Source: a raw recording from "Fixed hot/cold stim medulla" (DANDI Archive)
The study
The authors image neurons in live larval zebrafish by two-photon microscopy while the water flowing past is warmed and cooled, and ask how neurons of the medulla represent hot and cold stimuli.

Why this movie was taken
It is one of many recordings; optical planes were imaged one after another, each during its own run of the temperature sequence. This is plane index 12 of fish 89, 7 days post fertilisation, nac -/-; Elavl3-H2B:GCaMP6s, aimed at the medulla; neighbouring regions may be included. The indicator sits in neuronal nuclei: each small spot is a nucleus, brighter when its neuron is active. One grey panel, 0-1068 s, 171 frames, each a 6.3 s average of 15 raw frames, so faster changes are blurred. Pixels 0.893 µm; fixed contrast, light smoothing, no motion or bleaching correction; speckle is photon noise, focus may drift, and the view may be rotated or mirrored. Approximate temperatures: 25 °C at start; 18 by 76 s; 26 by 101 s; 24 by 134 s; 32 by 158 s; 29 by 193 s; 35 by 218 s; about 32.6 from 248-319 s; 18 from 408-496 s; 25 from 537-625 s; 32-33 from 651-740 s; 24-25 from 804-867 s; 18 from 918-969 s; 30 by 1003 s; 25 by 1049 s; 32 at end.

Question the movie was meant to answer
Does nuclear calcium signal in this plane change with water temperature, and if so, where and when?

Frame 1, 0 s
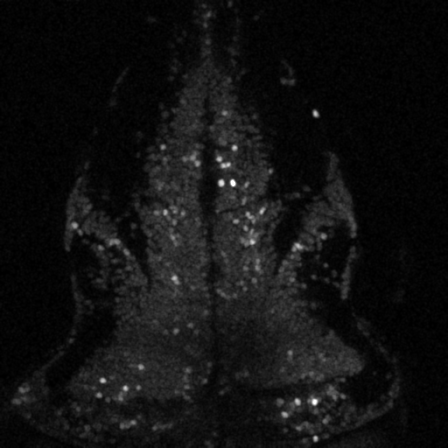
Neurons in the hindbrain of this larva sit at rest in about 25 °C water, before the temperature sequence has driven them. The tapering end is probably the caudal medulla leading toward the spinal cord. The broad end is probably rostral, with cerebellum and perhaps the edge of the tectum beyond it. Two dense columns of neuronal nuclei flank a midline gap, and the dark areas at their sides are probably neuropil or non-neural tissue such as the ear.

In zebrafish, trigeminal and other somatosensory neurons detect heat and cold in the skin and pass the signal to the hindbrain, where circuits turn it into swimming and turning commands. Spiking raises calcium, which reaches the nucleus and brightens GCaMP6s over seconds. Cooling and warming should therefore reveal neurons tuned to cold, to heat or to the change itself.

Most nuclei are uniformly dim, consistent with low calcium. A sparse minority are bright: a few beside the midline in the medulla, loose clusters in both columns further rostrally, and scattered nuclei at the rostral edge. These may be tonically active, or may simply express more indicator or be unhealthy; one frame cannot separate these. Left-right differences may partly reflect a tilted plane, so none can yet be called temperature-driven.

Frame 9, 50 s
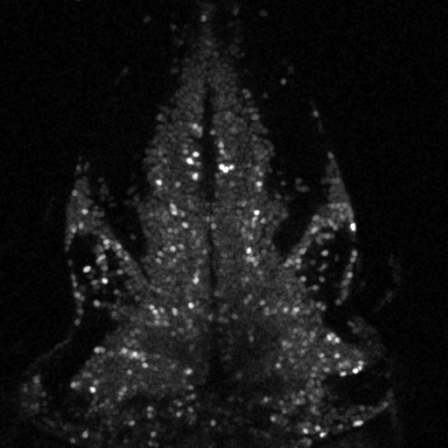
Neurons across the hindbrain are being recruited, probably by the cooling that brings the water to 18 °C by 76 s. Over the first 19 s the focus settles onto a somewhat different plane, so the bright nuclei at 0 s are a poor baseline. After about 25 s the same nuclei can be followed. A few brighten in the broad, presumed cerebellar region by 31 s, and many more do so on both sides by 44 s. By 50 s a transverse band at its border with the medulla and scattered medullary nuclei have joined.

The stepwise rise in previously dim nuclei of a steady plane fits calcium building up with spiking. The lateral cerebellar nuclei are probably granule cells, which receive sensory and motor signals through mossy fibres. Cold input could therefore drive them directly, or through arousal or swimming triggered by cooling. Cold tuning remains unproven until the responses repeat in later cold periods.

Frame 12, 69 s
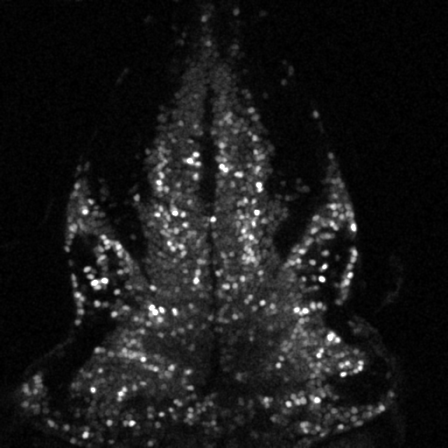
Recruitment is now spreading through the medulla as the water nears 18 °C. Neurons in a longitudinal column on each side of the midline brighten gradually to 63 s, then many more join by 69 s, including nuclei along the lateral edges further caudally. Neurons of the transverse band also strengthen, as do the nuclei in and around the lateral dark pockets. Those pockets are more likely neuropil bordered by cerebellar granule cells than ear.

Many of the same nuclei rise in place on both sides, while the most caudal medulla stays dim and a few bright nuclei near the midline fade. That selectivity fits calcium building in particular neurons better than a general gain in brightness, although a slight tissue shift around 63 s could move some nuclei into focus.

The late surge could mean that these neurons have higher cold thresholds, integrate input for longer, or were driven by a swim or arousal. Nuclear calcium also lags spiking, so the order of brightening need not be the order of firing.

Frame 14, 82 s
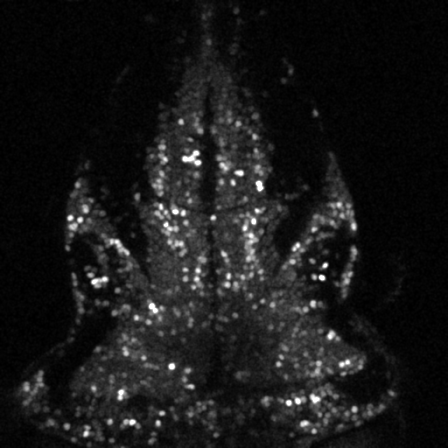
Different sets of neurons diverge as the water passes its 18 °C minimum and begins to rewarm. From 69 to 75 s most responses hold, while paired clusters beside the midline in the rostral medulla begin to brighten. By 82 s these clusters are stronger on both sides, as is the bright group beside the midline further caudally. Meanwhile, many neurons in the transverse band, the presumed cerebellum and the lateral pockets dim, but the longitudinal medullary columns stay largely active.

The fading neurons may respond to falling temperature, or adapt to cold. The late medial neurons could track absolute cold, lag behind it, respond to the start of warming, or follow a swim. Opposite changes within one plane argue against a uniform drop in signal. However, a thin dark seam across the medulla sharpens by 82 s, suggesting a small focus shift that could account for some of the losses and gains. Continued warming will help test these options.

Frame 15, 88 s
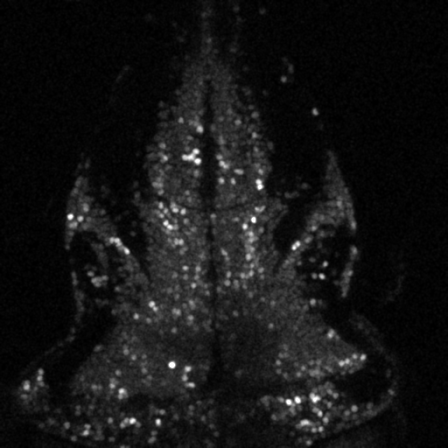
Much of the cold-period activity is now subsiding as the water rewarms through roughly 22 °C. Neurons of the longitudinal medullary columns, which had held their signal at 82 s, dim on both sides. The paired medial clusters in the rostral medulla also fade, having only just peaked, as do many neurons along the lateral strips and in their pockets. Loss of cold drive would do this, with nuclear calcium clearing over seconds after spiking slows, though adaptation or the end of a swim remains possible.

The medial clusters' brief rise makes a sustained response to warming less likely, and fits a lagging cold response or a transient one.

The decline is selective: the group beside the midline in the caudal medulla, paired nuclei in each lateral strip and much of the rostral edge stay bright, and a few medial nuclei strengthen. The seam is still visible, so a large focus change is unlikely, but a small one could explain isolated losses and gains.

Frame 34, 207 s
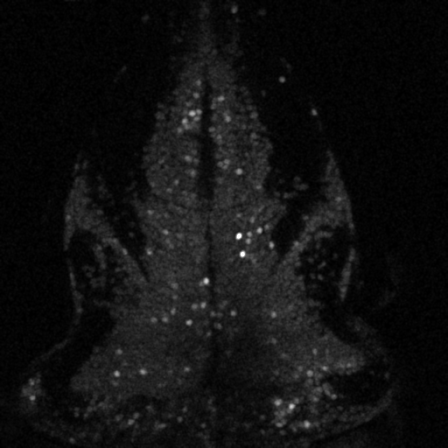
Most of the cold-period population has fallen silent and, in these samples, warming has not replaced it with comparable activity. Neurons of the longitudinal medullary columns, lateral strips and cerebellum are largely dim by 107 s, and most stay dim near 24 °C and through two climbs above 30 °C. This fits loss of cold drive, although adaptation or an early arousal response remains possible. The cluster beside the midline in the caudal medulla outlasts the others, still bright at 126 s, then dims as the water warms.

A sparse set of neurons may instead prefer warming. Small nuclei flanking the midline near the cerebellar border brighten at 151 s, partly persist at 170 s, are mostly dim at 188 s after mild cooling, and return at 207 s. A trio of neurons beside the midline near the caudal end also rises with the first climb above 30 °C, from 151 to 176 s, and is dimmer by 188 s. By 207 s two very bright medullary neurons on one side and a paramedian group caudal to the cold-period cluster have joined. The focal plane shifts, most at 119-138 s and again near 188 s, so heat tuning needs further repeats. Isolated flashes could equally be spontaneous or swim-related.

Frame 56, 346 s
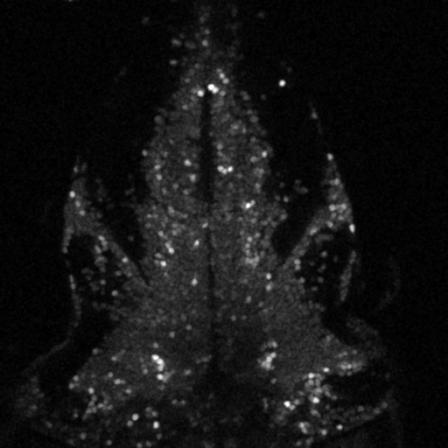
Neurons across the medulla and cerebellum are being recruited again soon after the water starts to fall from its 32.6 °C plateau. At 320 s activity is still modest, but by 346 s many nuclei in both longitudinal medullary columns, the lateral strips and the cerebellum have brightened, as in the first cooling. By interpolation the water is still near 28 °C, warmer than the starting bath, so these neurons probably respond to falling temperature, or to cold relative to recent warmth, rather than to a fixed cold threshold. Arousal or swimming could still contribute.

Heat first brought a brief burst. At 220 s, near the 35 °C peak, paramedian neurons of the caudal medulla (mainly on one side), rostral medullary neurons, parts of the lateral strips and the cerebellum flare together, and most subside by 226 s. Two other planes of this fish jump at the same moment, so heat probably evokes it, perhaps through swimming. A weaker flash with displaced tissue follows at 308 s.

Other groups behave differently. A paramedian group still bright at 232-239 s lies caudal to the cold-period cluster, which stays dim. Paired clusters in the medial cerebellum and nuclei at the caudal midline appear by 239-251 s, persist, then strengthen with cooling, so they are not simply heat-tuned. The caudal trio stays bright through most of the plateau, a better candidate for sustained warmth. Midline nuclei near the cerebellar border return at 276-302 s. The two very bright neurons of 207 s are dim by 232 s.

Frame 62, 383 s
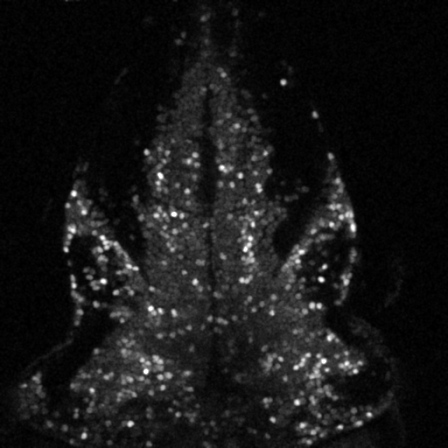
Cooling is drawing a growing population of hindbrain neurons into activity as the water falls from about 28 to roughly 22 °C by interpolation. Neurons of the medullary columns and lateral strips brighten steadily. Nuclei of the transverse band light up on one side by 358-364 s and then on both, and cerebellar neurons join mainly from 371 s. This second bilateral recruitment during cooling strengthens the case for temperature-linked activity. Its build-up over more than 30 s fits sustained or accumulating cold drive better than one brief swim, though repeated swimming or arousal remains possible.

The groups that persisted through the heat do the opposite. Neurons in the paired rostral clusters stay bright to about 358 s, then fade while their neighbours rise, and the caudal midline nuclei are mostly dim by 383 s. Their strengthening with early cooling was therefore short-lived, perhaps a lagging warm response or a transient one. The caudal midline gap also changes shape, so a focus shift may explain part of the caudal loss.

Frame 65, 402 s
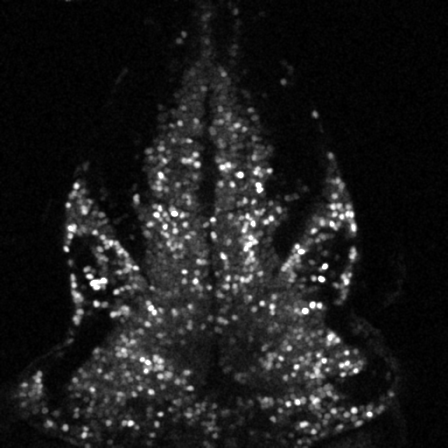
The final approach to 18 °C (about 22 to 19 °C here, by interpolation) recruits a further wave of medullary neurons on top of those already active. Both longitudinal columns strengthen through 396 s, and by 402 s many more nuclei have joined them, including small ones hugging the midline in the rostral medulla and others further caudally, while the caudal tip stays dim. A similar surge came near 18 °C in the first cooling, so some neurons probably need deeper cold or integrate it for longer.

In one lateral pocket, a tight group of neurons jumps in brightness by 396 s and holds. Its counterpart brightens only in a pair of nuclei, so this may be a local burst or a tilted plane. Presumed cerebellar neurons change less, with gains and losses mixed.

The thin seam across the medulla also reappears from 390 s, as it did near the first minimum. Tissue may therefore shift reproducibly with temperature, so repetition alone cannot rule out focus for individual nuclei.

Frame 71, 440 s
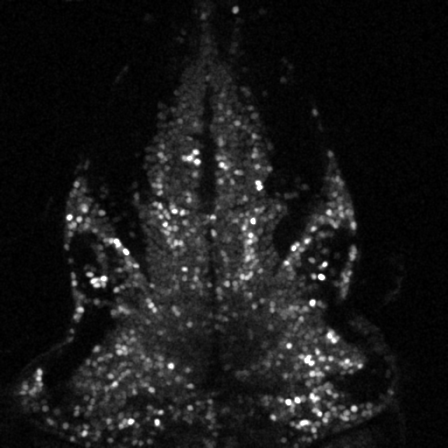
The cold response reaches its peak and most of its neurons then quieten although the water is still at 18 °C. Recruitment in both medullary columns climbs until about 415 s, some 7 s after the water levels off, and a few neurons at the caudal tip join faintly; lagging nuclear calcium could account for the delay. The medulla then dims progressively on both sides, to about half its peak response by 440 s, when many neurons of the transverse band, the small nuclei hugging the rostral midline and much of both longitudinal columns have faded. Since cold persists, these neurons do not simply encode absolute cold. They probably signal cooling or adapt to steady cold, through receptor adaptation or inhibition within the circuit; waning arousal or swimming could also contribute. The decline at 88 s therefore need not have required rewarming.

A minority holds its signal: the paramedian cluster in the caudal medulla, which was dim in the heat, the tight pocket group with its opposite pair, parts of the columns, and cerebellar groups mainly on one side. These are better candidates for sustained cold coding. The fading seam suggests a slight focus shift, but the broad decline across many nuclei that remain visible points mainly to falling calcium.

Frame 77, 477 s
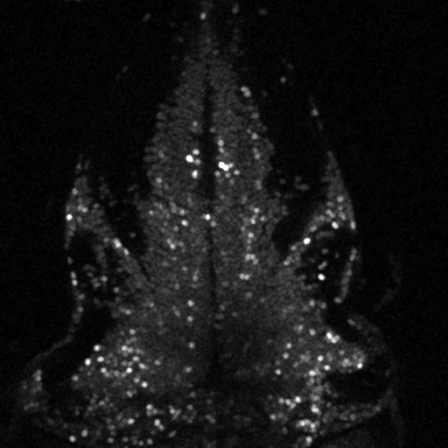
Adaptation to steady 18 °C continues, and the hindbrain is shifting from broad recruitment to a smaller set of active neurons. Neurons of both longitudinal columns and the transverse band dim gradually on both sides, although some column nuclei stay bright. The tight pocket group fades until its nuclei are only faintly visible, so it no longer looks like a sustained cold coder; one opposite pocket nucleus remains bright.

The caudal paramedian cluster does not adapt: it persists on one side and, after dipping near 440 s, recovers on the other by 459-465 s, becoming clearly bilateral. Because it was dim through the sustained heat and stays high in steady cold, it may carry absolute temperature tonically, where the columns report change; a slow state such as arousal that follows temperature is not excluded. A few nuclei along one side of the midline near the cerebellar border also appear from 465 s, which, if they belong to the earlier warm-associated group, weakens its heat tuning.

Most presumed granule cells that change now dim, on both sides, while a minority brighten, so adaptation is uneven among them.

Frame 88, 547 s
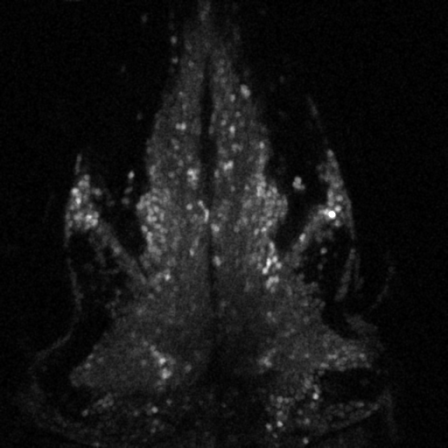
Rewarming silences most of what remained of the cold response, and the fish then probably makes a strong movement. Column neurons that outlasted adaptation hold through about 503 s, then dim on both sides by 515 s as the water passes roughly 21 °C by interpolation. By 534 s the medulla is nearly quiet. This timing suggests that a minority carried sustained cold drive, beyond the cooling response. Presumed granule cells on one side had already begun fading by 490 s, still at 18 °C, so adaptation explains part of their loss. The caudal paramedian cluster stays at its cold level to about 509 s and weakens only as the water nears 24 °C, which fits tonic cold coding with a higher cut-off than the columns. A midline pair also outlasts the columns.

By 547 s, with the water already near 25 °C, neurons along both lateral medullary margins and in the lateral strips are suddenly bright. Nuclei are smeared and the tissue outline is displaced, so swimming or struggling probably recruited motor and sensory-feedback neurons. However, movement also brings other nuclei into the plane, so this surge cannot be called a warming response.

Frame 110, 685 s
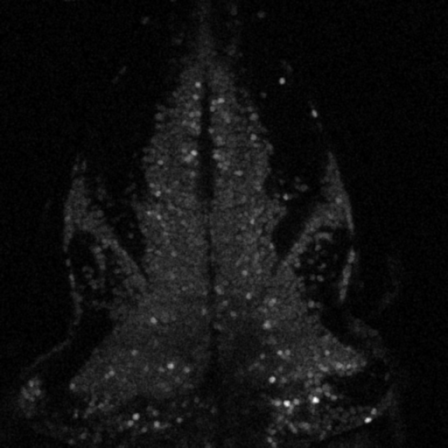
The movement-linked activity lasts about two samples, and rewarming to above 30 °C brings no broad response like that of cooling. At 553 s the nuclei are sharp again, yet neurons of both lateral medullary margins and the lateral strips are still bright; by 559 s they are mostly dim. The tissue stays displaced well beyond that, so a change of plane alone cannot explain the flare, which fits calcium from a brief bout.

The caudal paramedian cluster, faint while the plane is displaced, is clearly visible on both sides by 603-622 s at a level between those of cold and heat, and fades by 660 s as the water warms. This graded level fits tonic coding of temperature better than a state independent of it.

A patch of nuclei on one side near the cerebellar border lights up at 616 s and fades over the next 12-25 s, and a lateral medullary and strip group brightens mainly at 653-666 s; these look spontaneous or swim-related. Sparse nuclei flanking the caudal midline brighten by 653-660 s and partly persist at 685 s near 33 °C, among them the trio that brightened in the earlier heat, which strengthens its case as heat-responsive. Some presumed cerebellar neurons strengthen mainly on one side. The caudal outline and midline gap also change, so a focus shift could reveal some of these.

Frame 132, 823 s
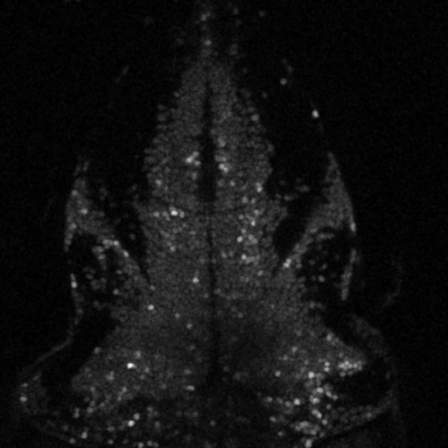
Cooling recruits the hindbrain for a third time, but far more weakly, as the water falls from about 32 to 25 °C. Apart from brief flashes in a few medullary nuclei at 710-729 s, the columns are quiet in sustained heat. A few neurons in both columns begin to brighten by 754 s and others join through 779-804 s, with the strips. At 25 °C only about half as many column neurons are bright as when the previous, faster cooling passed the same temperature. Cooling rate therefore probably matters. Since the columns were nearly silent when the water reached 25 °C by warming, they probably report falling temperature or recent thermal history rather than absolute cold, though arousal could add drive. By 823 s, with water steady near 25 °C, many have dimmed, consistent with adaptation.

Presumed cerebellar neurons, in an arc on one side and in the paired medial clusters, brighten by about 729 s, before cooling starts, stay high to about 798 s and fade by 823 s, so cooling alone cannot explain them. Caudal midline nuclei again strengthen from late heat into early cooling, then vanish, repeating the first hot plateau; the changing midline gap keeps a focus shift possible. The caudal trio is dim by 741 s, before the water has cooled. The caudal paramedian cluster regains brightness gradually on both sides as the water cools.

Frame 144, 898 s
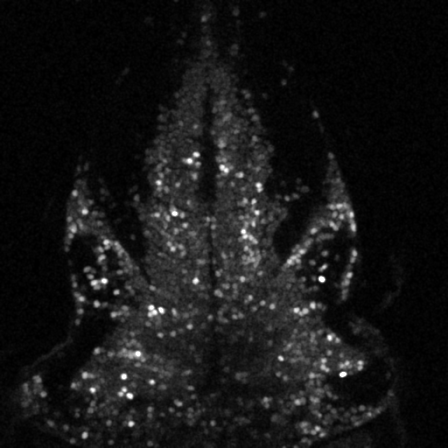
Cooling recruits the hindbrain a fourth time, after a lull in which the third response faded. With water steady near 25 °C, column and strip neurons dim further to 848 s, supporting adaptation once cooling stops. After the water starts falling at about 867 s, presumed cerebellar neurons brighten on both sides by 873 s and the transverse band joins by 886 s. By 898 s, near 20-21 °C by interpolation, both columns, strips and lateral pockets are strongly active, while the caudal tip stays dim.

This order resembles the first cooling, and nuclei brighten in place within a largely steady outline, so rising calcium explains this better than focus, though arousal or swimming could add drive. Only a few band neurons were bright when the third cooling stopped near 25 °C, so most of them probably need colder water, as well as falling temperature.

The caudal paramedian cluster is the exception to the lull: it keeps brightening slowly on both sides as the water drifts from 25 to 24 °C, then strengthens further with cooling. That fits a tonic signal that grows as the water gets colder.

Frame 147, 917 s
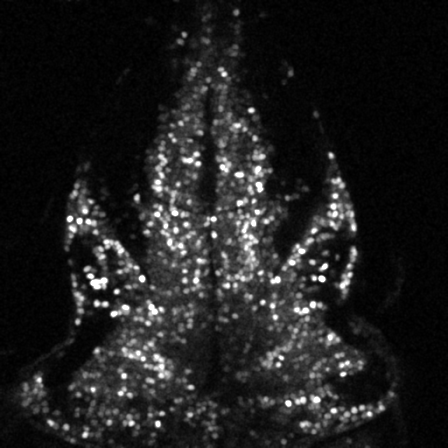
The last few degrees of cooling, from about 20 to 18 °C by interpolation, trigger a medullary recruitment as broad as the peak of the second cooling. Both longitudinal columns change only modestly by 905 s, then surge by 911-917 s, when roughly two thirds of the medullary neurons that can be followed are bright. New neurons join along the midline, in the transverse band and at the caudal tip, where only a fainter, smaller response had accompanied the second cooling's peak. Presumed cerebellar neurons brighten on both sides too, though a few there dim.

A similar surge came near 18 °C in the first two coolings, but the third, which stopped near 25 °C, brought none as strong. That cooling was about as large and nearly as fast, so these neurons probably need low absolute temperature as well as falling temperature. A cold-triggered swim or arousal could amplify them. Nuclei stay sharp within a steady outline, so large movement or refocusing is unlikely.

The tight pocket group and its opposite pair strengthen again, so its earlier jump now looks like a repeatable cold response rather than a chance burst.

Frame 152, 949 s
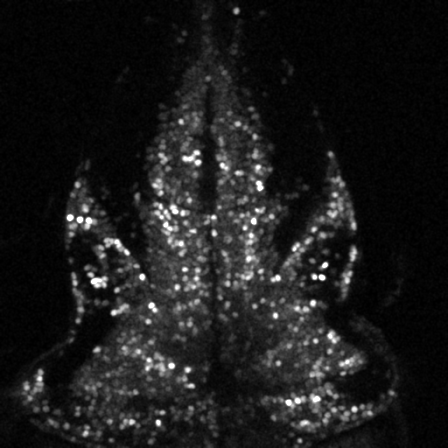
Adaptation begins soon after the water settles at 18 °C, but it is slower than in the second cold plateau. Neurons at the caudal tip lose most of their signal by 924-930 s, while those of both longitudinal columns, the transverse band and the lateral strips dim gradually to 949 s. About 32 s after its peak the medullary response still holds roughly three quarters of its size, against about two fifths last time, although the water is equally cold. This cooling started from about 24 °C rather than 32 °C, so recent thermal history may set how fast the circuit adapts; ongoing swimming or arousal could also sustain it. The caudal neurons' brief activity fits a transient drive at the end of cooling.

Nuclei stay sharp in a stable outline, and neighbours diverge, so defocus is unlikely to explain the decline. Many column neurons, the tight pocket group with its opposite counterpart, a short row in one lateral strip and the caudal paramedian cluster stay bright. The pocket group also outlasted the columns' first decline last time before fading, so it probably adapts more slowly. Presumed cerebellar neurons change unevenly, with medial losses and some lateral gains, arguing against uniform inhibition.

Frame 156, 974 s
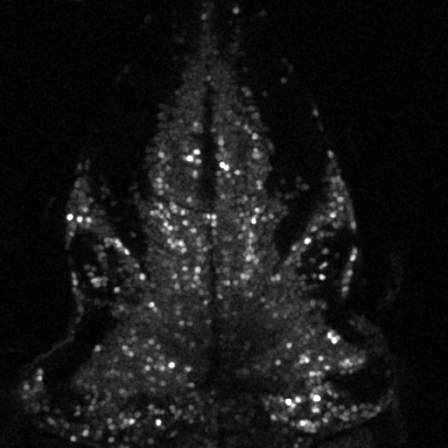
Slow adaptation to 18 °C continues, and the start of rewarming then hastens the loss of cold-driven activity. Neurons of the transverse band have lost about half of their peak response by 961 s, before the water warms, so they adapt to steady cold faster than the columns. Column neurons hold unevenly, at about two thirds of their peak, to 967 s, then dim sharply on both sides by 974 s, when the water has warmed by only about 1 °C, to near 19 °C by interpolation. That fits withdrawal of residual cold drive, as in the second rewarming, and suggests sensitivity to the change itself, although one time step cannot exclude continued adaptation.

The tight pocket group stays bright to 967 s, then drops. It faded in steady cold last time, so slow adaptation and warming may both contribute.

The caudal paramedian cluster persists on both sides, again fitting a tonic cold signal. A midline pair in the medulla also becomes more distinct from 967 s, as a midline pair outlasted the columns before. Presumed cerebellar neurons thin out mainly on one side. Nuclei stay sharp, so large defocus is unlikely.

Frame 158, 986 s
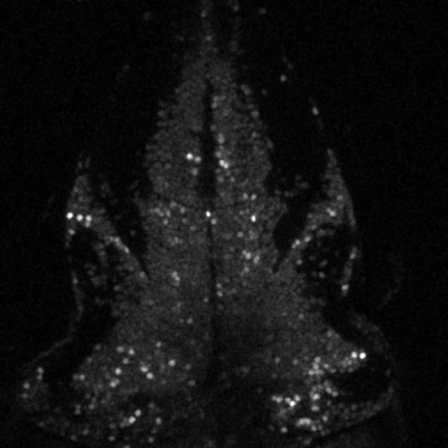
Rewarming now removes nearly all that remained of the cold response. Neurons of both longitudinal columns dim clearly by 980 s and are mostly quiet by 986 s, as the water passes from roughly 19 to 23 °C by interpolation. This loss is much faster than the gradual decline at steady 18 °C, which strengthens the case that warming withdraws residual cold drive. Because nuclear calcium clears over seconds, spiking probably stopped earlier. The tight pocket group and its opposite counterpart fade alongside them.

The survivors are few. A row of three neurons in one lateral strip stays bright throughout, and one midline neuron persists as its partner dims. The caudal paramedian cluster weakens but outlasts the columns, as expected if it signals absolute cold and the columns mainly its change.

Presumed cerebellar neurons exchange activity: a lateral pair fades while two neurons at the nearby lateral tip brighten, and scattered nuclei appear on the opposite side. These may be early warming responses, but the midline gap changes shape, so a small focus shift could contribute.

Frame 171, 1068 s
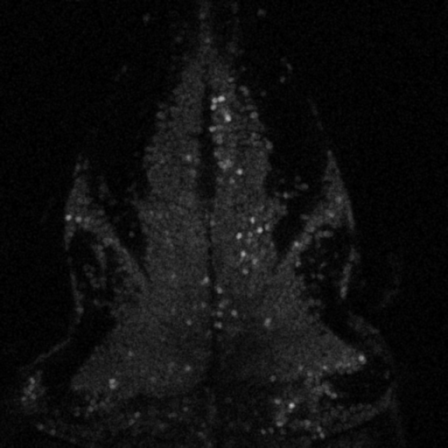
A brief surge interrupts the quiet of rewarming. At 993-999 s, as the water passes about 26-28 °C by interpolation, neurons of both lateral medullary margins, the lateral strips, a transverse row across the mid-medulla and the medial cerebellum brighten together, and most are dim by 1005 s. The nuclei are smeared at 993 s and the tissue is displaced by about 4 µm at 999 s, as large a shift as any here, so a swim or struggle is likely, and the pattern partly repeats that of 547-553 s. At 999 s nuclei are sharp and still bright, so real activity contributes. Two other planes of this fish surge at the same moment, so the rapid warming probably triggers it.

Cooling from 30 to about 25 °C by 1049 s then evokes only faint column activity, weaker than the third cooling. A falling temperature alone may not suffice, but the drop is smaller and the plane is displaced at 1030-1049 s, so the comparison is not clean.

The caudal trio beside the midline is bright at 1005-1018 s near 30 °C, dim by 1043 s after cooling, and bright again at 1068 s near 32 °C. It has done this in every warming above 30 °C and stays dim in cold, so it is the best heat-responsive candidate. Nuclei flanking the midline near the cerebellar border and one-sided medullary neurons also brighten at 1068 s, resembling 207 s, but the plane sits similarly both times, so focus may contribute.

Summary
Temperature-sensing neurons in the skin presumably feed these hindbrain circuits, and spiking raises the nuclear calcium that GCaMP6s reports. Cooling to 18 °C strongly recruited neurons in both medullary columns, the lateral strips, the transverse band and the presumed cerebellum at about 44-82, 346-421 and 873-917 s, with a further wave over the last few degrees (69-75, 402-415 and 911-917 s). Cooling from 32 to only 25 °C (754-804 s) recruited far fewer. Activity then fell while the cold persisted, quickly at 421-477 s and more slowly at 924-967 s, so most neurons adapt. Rewarming silenced the remainder (503-534 and 974-986 s). A paramedian cluster in the caudal medulla behaved differently: high throughout cold, intermediate near 25 °C and low in heat, it fits a tonic cold signal. Heat left most of the medulla quiet, but a trio beside the caudal midline brightened in every warming above 30 °C. Brief widespread surges at 220, 547-553 and 993-999 s were probably linked to swimming; those at 220 and 993 s also appear in other planes of this fish, so warming probably evoked them.

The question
Largely answered. Nuclear calcium does change with temperature. Cooling gives the clear result: broad bilateral recruitment across medulla and presumed cerebellum repeats each time the water falls to 18 °C, mostly in the same nuclei, then adapts and falls with rewarming; another plane of this fish does the same. The frames at 415 and 917 s, set against the sparse activity at 207 and 1068 s, show the contrast. The coolings to 25 °C at 804 and 1049 s evoked weak or faint responses, so falling temperature alone is not sufficient. Warming responses are sparse, and some coincide with focus shifts, though the caudal trio repeats across different focal states. The movie cannot fully separate temperature coding from arousal or swimming, since behaviour is not shown. Averaging and slow nuclear calcium also hide the firing order.

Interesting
1. Two cold codes coexist: columns that surge near 18 °C and adapt, and a paramedian cluster that barely adapts and follows absolute cold with little lag. The columns may combine falling temperature with a low threshold. Moderate to high confidence for the contrast, moderate for the mechanism; test by varying cooling rate, end point and prior heat independently, with tail tracking.

2. The caudal trio brightens at 151-176, 214-327, 653-685, 993-1018 and 1068 s and stays dim in cold. It had already dimmed by 741 s, at 32 °C, so it may adapt to heat. Moderate confidence. One-sided medullary neurons at 207 and 1068 s are a weaker candidate, because the plane sits similarly at both times. Test with repeated warm steps and volumetric imaging.

3. A tight group in one lateral pocket, with some opposite partners, outlasts the columns' decline at 440 s and stays bright at 949 s; it faded in steady cold the first time but only with rewarming the second. The whole medulla also adapted more slowly in that last cold period, which followed 24 °C rather than 32 °C. Recent heat may speed adaptation. Moderate confidence for slow adaptation, low for the cause. Test with equal cold steps from different starting temperatures and a granule-cell label.

